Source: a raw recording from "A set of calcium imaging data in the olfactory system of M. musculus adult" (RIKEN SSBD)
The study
In vivo two-photon GCaMP imaging of the adult mouse olfactory system, from sensory neurons to mitral/tufted cells, comparing activity during nasal airflow and during odors at several dilutions.

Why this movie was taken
It is one trial of many in a series on mechanosensory (airflow) responses, not chosen for what it shows; it may be uneventful. It films olfactory sensory neuron cell bodies in the olfactory epithelium of a living mouse; the site and odor stimulus are inferred from a folder name. GCaMP (variant not recorded) brightens when calcium rises. Artificial sniffing is inferred at one cycle per 0.6 s. An unnamed odor probably starts at about 49 s; stimulus times were not recorded. Both panels show the same 509 x 24 µm strip (0.66 µm per pixel, enlarged 3x). Top: fluorescence in gray. Bottom: dF/F against the 42-47 s mean, blurred: black no change, red +18%, yellow +48%, white +90% or more, blue -15%, cyan -30%. 282 frames, 0.106 s apart, each the mean of 3 scans, cover 30.0-59.8 s of a 60 s recording. No motion or bleaching correction; airflow may move tissue.

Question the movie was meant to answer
Does calcium in these cell bodies change during artificial sniffing or the probable odor period, and if so when and where?

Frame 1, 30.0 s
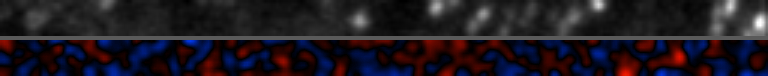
The strip crosses the olfactory epithelium of a living mouse, where each olfactory sensory neuron is a bipolar cell with a ciliated dendrite facing the nasal air and an axon running to the bulb. From other work, odorant binding to receptors on the cilia drives G-olf and adenylyl cyclase III; cAMP opens CNG channels, calcium enters, and chloride efflux boosts the depolarization. Spikes then open voltage-gated calcium channels in the soma, so GCaMP there mostly reports firing, smoothed over hundreds of milliseconds. Some of these neurons also respond to airflow pressure, apparently through the same cascade. The trial asks whether somatic calcium follows the 0.6 s artificial sniffs, about six frames each, or rises with the probable odor near 49 s.

At present the population shows no coordinated response. A handful of compact, soma-sized profiles stand out from dim neighbours, most of them toward one end of the strip; their brightness could reflect GCaMP expression or resting calcium as easily as activity. Relative to the 42–47 s reference, small rises and falls are intermixed and mostly do not outline those somata, as photon noise would produce. A few stronger patches near the brighter cells could be spontaneous firing, but one frame cannot show that.

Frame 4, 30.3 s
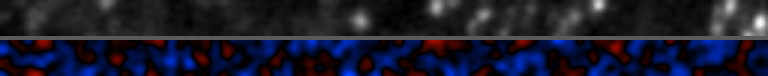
The sensory neurons show no resolvable calcium event over these 0.3 s, about half an artificial sniff. The same somata keep their places and nearly the same brightness, while the small rises and falls rearrange from one frame to the next. The stronger patches near the bright cells at 30.0 s had gone by the next frame, about 0.1 s later. GCaMP transients in a soma usually take hundreds of milliseconds to decay, so this weakens the earlier suggestion of spontaneous firing and favours noise.

By 30.3 s slightly more of the strip lies below the reference, but the dip is shallow, appears within one frame, and covers dim tissue as well as cell bodies. Neurons shutting down individually would not look like that; a slight focal shift as airflow moves the epithelium, or a fluctuation in overall signal, is more likely. Only a dip that recurs every 0.6 s would tie it to the sniff cycle.

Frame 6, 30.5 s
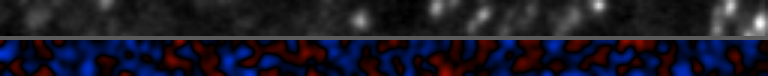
The sensory neurons still show no calcium event, and the observations now span nearly one full inferred sniff cycle. Every bright soma holds its brightness, and no cell body stays above or below its reference for more than a frame or two. One soma in the end cluster falls slightly below reference, returns close to it 0.1 s later, then dips again. GCaMP would smooth out somatic calcium changes that fast, so this is probably photon noise.

The shallow dip at 30.3 s has partly eased, with rises and falls more evenly mixed across cells and dim tissue, which again suggests a passing fluctuation in signal rather than lost firing.

This rules out only a large response in this cycle. A sniff-locked modulation of a few percent would be hidden at this noise level. A steady airflow-driven calcium level would also go unseen if the same sniffing continued through the 42–47 s reference.

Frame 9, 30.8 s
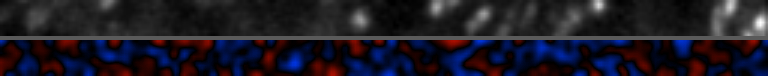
Several olfactory sensory neurons dim together for about 0.2 s and then recover, which is more likely tissue movement than a change in calcium. At 30.6–30.7 s the isolated bright soma midway along the strip falls below its reference, and by 30.7 s so do at least two other bright somata, while much of the dim tissue between cells rises slightly. By 30.8 s these cells are back near reference and the mix of small rises and falls has returned.

Because these dips sit on cell bodies, photon noise alone explains them poorly. Reduced firing should not brighten the surroundings, and GCaMP would probably not dim and recover so quickly. A small focal or sideways shift would carry bright somata partly out of the imaging plane and blur their light into neighbouring tissue; airflow pressure could cause it, as could breathing or heartbeat. If it follows the sniff, it should recur near 31.3 s. No neuron shows a sustained calcium rise.

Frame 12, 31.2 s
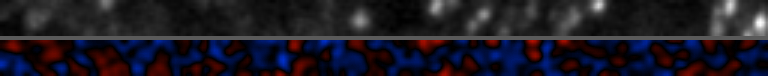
The sensory neurons show no calcium response over this interval, which together with the earlier frames spans about two inferred sniff cycles. The bright somata hold their positions and nearly their brightness, while small rises and falls rearrange in every frame across cells and dim tissue alike. One faint soma in the group of cells toward the brighter end rises above its reference at 31.2 s, but only in that frame. A real GCaMP transient should outlast it by several frames, so for now noise is the simpler reading.

The dip that hit several somata at 30.6–30.7 s has not returned by 31.2 s, when the isolated midway soma sits near or slightly above its reference. That weakens a sniff-locked tissue shift, though 31.3 s is still to come. Somewhat more of the strip lies below reference at 31.0–31.1 s, roughly one cycle after the shallow dip at 30.3 s; with such weak changes, one repeat could be chance.

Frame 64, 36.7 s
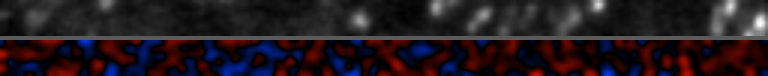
The sensory neurons are in the same state at 36.7 s as at 31.2 s, with the same somata at similar brightness and none holding a calcium rise. What does happen is a rhythm of brief tissue shifts: at about 31.8, 32.9, 33.9, 35.1 and 36.2 s much of the strip lifts for 0.1-0.3 s, mostly in dim tissue, and then falls back. At 36.2 s, one of the strongest, the lift has a median of about 7%, while the isolated midway soma falls about 5% and the bright one in the group nearer the brighter end about 11%. In the end cluster one bright soma brightens by nearly 20% as a neighbour dims.

A calcium response should brighten somata and fade over several frames. Brighter surroundings, dimmer cell bodies and opposite changes in adjacent cells fit a shift in focus or sideways, and the same pattern appeared at 30.7 s. These shifts come about every 1.1 s, nearly two inferred sniffs apart, so they do not follow each 0.6 s sniff. Spontaneous breathing, or another body rhythm independent of the artificial airflow, is probably moving the epithelium.

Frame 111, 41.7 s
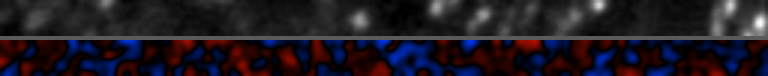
The sensory neurons remain at their resting calcium level, with the same somata at similar brightness at 36.7 and 41.7 s. No cell body holds a rise or fall long enough to resemble a GCaMP transient. The mean signal also shows no obvious drift toward the 42–47 s reference, so neither bleaching nor a slow change in resting calcium is apparent before the probable odor.

The tissue rhythm continues, with strip-wide lifts near 37.3, 38.4, 39.4, 40.4-40.5 and 41.5 s. The 41.5 s lift is the strongest of these: dim tissue brightens, one soma in the end cluster gains about 18%, and the midway soma and the bright one in the group nearer the brighter end lose about 10% each, all within 0.1-0.2 s. The same cells change in the same directions each time, so displacement of the epithelium is again more likely than firing. The 1.1 s spacing still differs from the 0.6 s inferred sniff, which favours breathing or another body rhythm over the artificial airflow. A small sniff-locked calcium signal could remain hidden beneath it.

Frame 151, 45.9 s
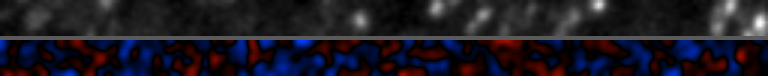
The sensory neurons remain at rest, with the same somata at nearly the same brightness at 41.7 and 45.9 s and none holding a calcium rise. The 1.1 s tissue rhythm goes on, with a weak lift at 42.4 s and clearer ones near 43.4, 44.5 and 45.6-45.7 s.

The lift at 45.6-45.7 s covers over half the strip, mostly dim tissue and part of the end cluster, and has nearly gone by 45.8 s. At its height the midway soma and the bright one in the group nearer the brighter end dip by about 5-7%. At 44.5 s the same two fall by about 8-11% while one end-cluster soma gains 15%. A rise spanning cells and the tissue between them, with the same bright somata dimming each time, is unlike separate neurons firing and supports repeated displacement. Between 43.5 and 44.3 s most of the strip instead sits 2-3% low, too shallow and general to mean that neurons fell silent.

These frames lie inside the 42–47 s reference, so they set the pre-odor baseline and cannot reveal a steady airflow response.

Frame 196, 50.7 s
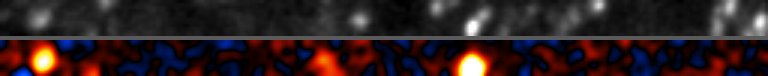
A few olfactory sensory neurons now raise their calcium strongly while most do not, as expected of a selective odor response. A dim soma in the group nearer the brighter end starts first, near 48.5 s, passes +90% by about 49.2 s and keeps brightening in raw fluorescence until about 50 s. Its climb is uneven, fastest near 48.6, 49.1-49.2 and 49.7-49.8 s. That spacing is about one inferred sniff, so each sniff may be adding calcium, although a tissue shift at 49.2 s overlaps the second step.

A cell near the dimmer end starts near 48.8 s, gains about 40-50% by 49.5 s and roughly 80% by 50.7 s. Its rise centres about 6 µm from the faint soma visible there at rest, so it may be a neighbour with little resting signal. A diffuse patch beside the midway soma reaches nearly 30%, perhaps from an out-of-focus cell, and a fainter site at the strip edge gains about 20%.

These rises last over a second while neighbours keep their places and brightness, so movement cannot explain them. Each neuron usually expresses one receptor type, so probably only these carry receptors sensitive to this odor. The brief strip-wide lifts continue every 1.1 s (46.9, 48.0, 49.2 and 50.3 s).

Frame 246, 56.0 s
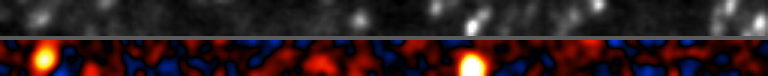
The responding sensory neurons pass their calcium peak and begin to decline, still well above rest at 56.0 s, about 7.5 s after the first rise. The cell near the dimmer end climbs to +90% or more by about 51 s, peaks near 52 s and has fallen to roughly 75% at 56.0 s. The strongest soma stays above the dF/F scale, but in raw fluorescence it peaks near 52 s and has lost about a tenth of its rise by 56.0 s. The diffuse patch beside the midway soma falls faster, from nearly 40% near 51.5 s to about 20%. The site at the strip edge peaks at about 30% and falls to just under 20%, so it is probably another weakly responding neuron.

Most neighbours stay within about 5% of reference, so a loss of focus or general bleaching explains this poorly. Sensory adaptation or falling odor at the epithelium could both cause it. Each sniff probably renews cAMP signalling and firing before calcium is cleared, although odorant lingering in the mucus would look similar. No clear 0.6 s ripple appears on the falling signal.

Strip-wide lifts recur about every 1.1 s, including 51.2, 52.4, 53.4 and 55.5 s, and again suggest tissue movement.

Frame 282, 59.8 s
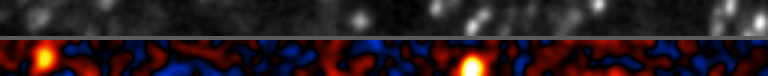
The responding sensory neurons still hold raised calcium about 11 s after the first rise, but the decline that began near 52 s continues. The strongest soma loses about a third of its raw fluorescence gain between 56.0 and 59.8 s, although its core stays at or near the top of the dF/F scale. The cell near the dimmer end falls from about 75% to roughly 50%, and the diffuse patch beside the midway soma halves to about 10% and breaks up. The site at the strip edge weakens only slightly, to about 15%; it flickers in single frames but stays above reference on average.

Neighbours stay near reference, which argues against bleaching or a general focus drift. Partial adaptation, perhaps through calcium-calmodulin desensitizing CNG channels, or falling odor concentration are both plausible; without a recorded offset they cannot be separated.

The cell near the dimmer end, now below the top of the scale, shows no 0.6 s ripple above the noise. The lifts at 56.5, 57.7 and 58.7-58.9 s keep the 1.1 s tissue rhythm. This trial thus shows a selective response around the probable odor period that outlasts many sniffs, with no resolvable sniff-locked ripple once it is established.

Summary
Olfactory sensory neurons convert odorant binding on their cilia into cAMP, CNG-channel current and spikes. Somatic GCaMP mainly reports the calcium that enters with firing. From 30 s to about 48 s these neurons stayed at rest: the same somata kept similar brightness and none held a rise. Throughout the movie, brief strip-wide lifts recur about every 1.1 s, with the same bright somata dimming each time. This looks like rhythmic tissue movement, probably breathing, not firing.

The strongest neuron's rise starts near 48.5 s, passes +90% by about 49.2 s and continues in raw fluorescence until about 50 s. A cell near the dimmer end starts near 48.8 s and reaches +90% by about 51 s. A diffuse patch beside the midway soma and a site at the strip edge peak at nearly 40% and 30%. Most neighbours stayed within about 5% of reference. All four sites peak near 52 s and then decline; at 59.8 s the two strong cells keep roughly 60% and 40% of their raw peak gain. Partial adaptation or falling odor concentration would both fit.

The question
The movie answers mostly yes for the probable odor period. Calcium rises in two cells and more weakly at two other sites. The same four sites respond in three other trials of this field, with the strongest cell starting between 48.4 and 48.8 s each time, so chance spontaneous firing is very unlikely. Stimulus times were not recorded, and the 49 s estimate itself came from such signals, so an odor cannot be separated from another timed stimulus.

For sniffing the answer is weaker. A 0.6 s fluctuation of about 1% exists before the odor, but bright somata dim as the surroundings brighten, in the same pattern as the 1.1 s lifts. Once that shared movement is removed little remains in the somata, and a 2% ripple would have shown. So airflow probably moves the tissue, with no clear calcium change in the resting cells. The strongest cell's rise does come in steps about 0.6 s apart, which may be sniff-driven. A steady airflow response already present in the 42–47 s reference would be invisible.

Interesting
1. The two strong responders differ in speed: one passes +90% within about 0.7 s, the other takes about 2 s. They may carry receptors of different affinity, although GCaMP level or focus could contribute. Sure of the difference, unsure of the cause. Test with a dilution series, then receptor identification.

2. Calcium peaks about 3.5 s after onset and then falls steadily while still raised at 11 s. Adaptation is a good candidate: calmodulin modulates the olfactory CNG channel [PMC12549891], and long odor exposure reduces input from the nose to the bulb [PMC4585128]. Declining odor would look the same. Sure of the decline, unsure of the mechanism. Test by recording odor concentration by photoionization, stopping airflow mid-response, and varying sniff rate.

3. The strongest cell's rise may climb sniff by sniff, fastest near 48.6, 49.1–49.2 and 49.7–49.8 s. In awake mice, sensory neuron responses can follow single breaths [PMC9354957]. Low confidence, because tissue movement overlaps one step. Test with recorded sniff pressure, motion correction and a different sniff rate.

4. The clear responders were dim at rest, while the brightest somata did not respond. Bright cells may simply express more GCaMP, have high resting calcium, or lack a suitable receptor; dF/F also favours dim cells, though both strong responders brightened in raw fluorescence too. Low confidence with so few cells. Test with an odor panel, forskolin to activate adenylyl cyclase, and a calcium-insensitive co-label.

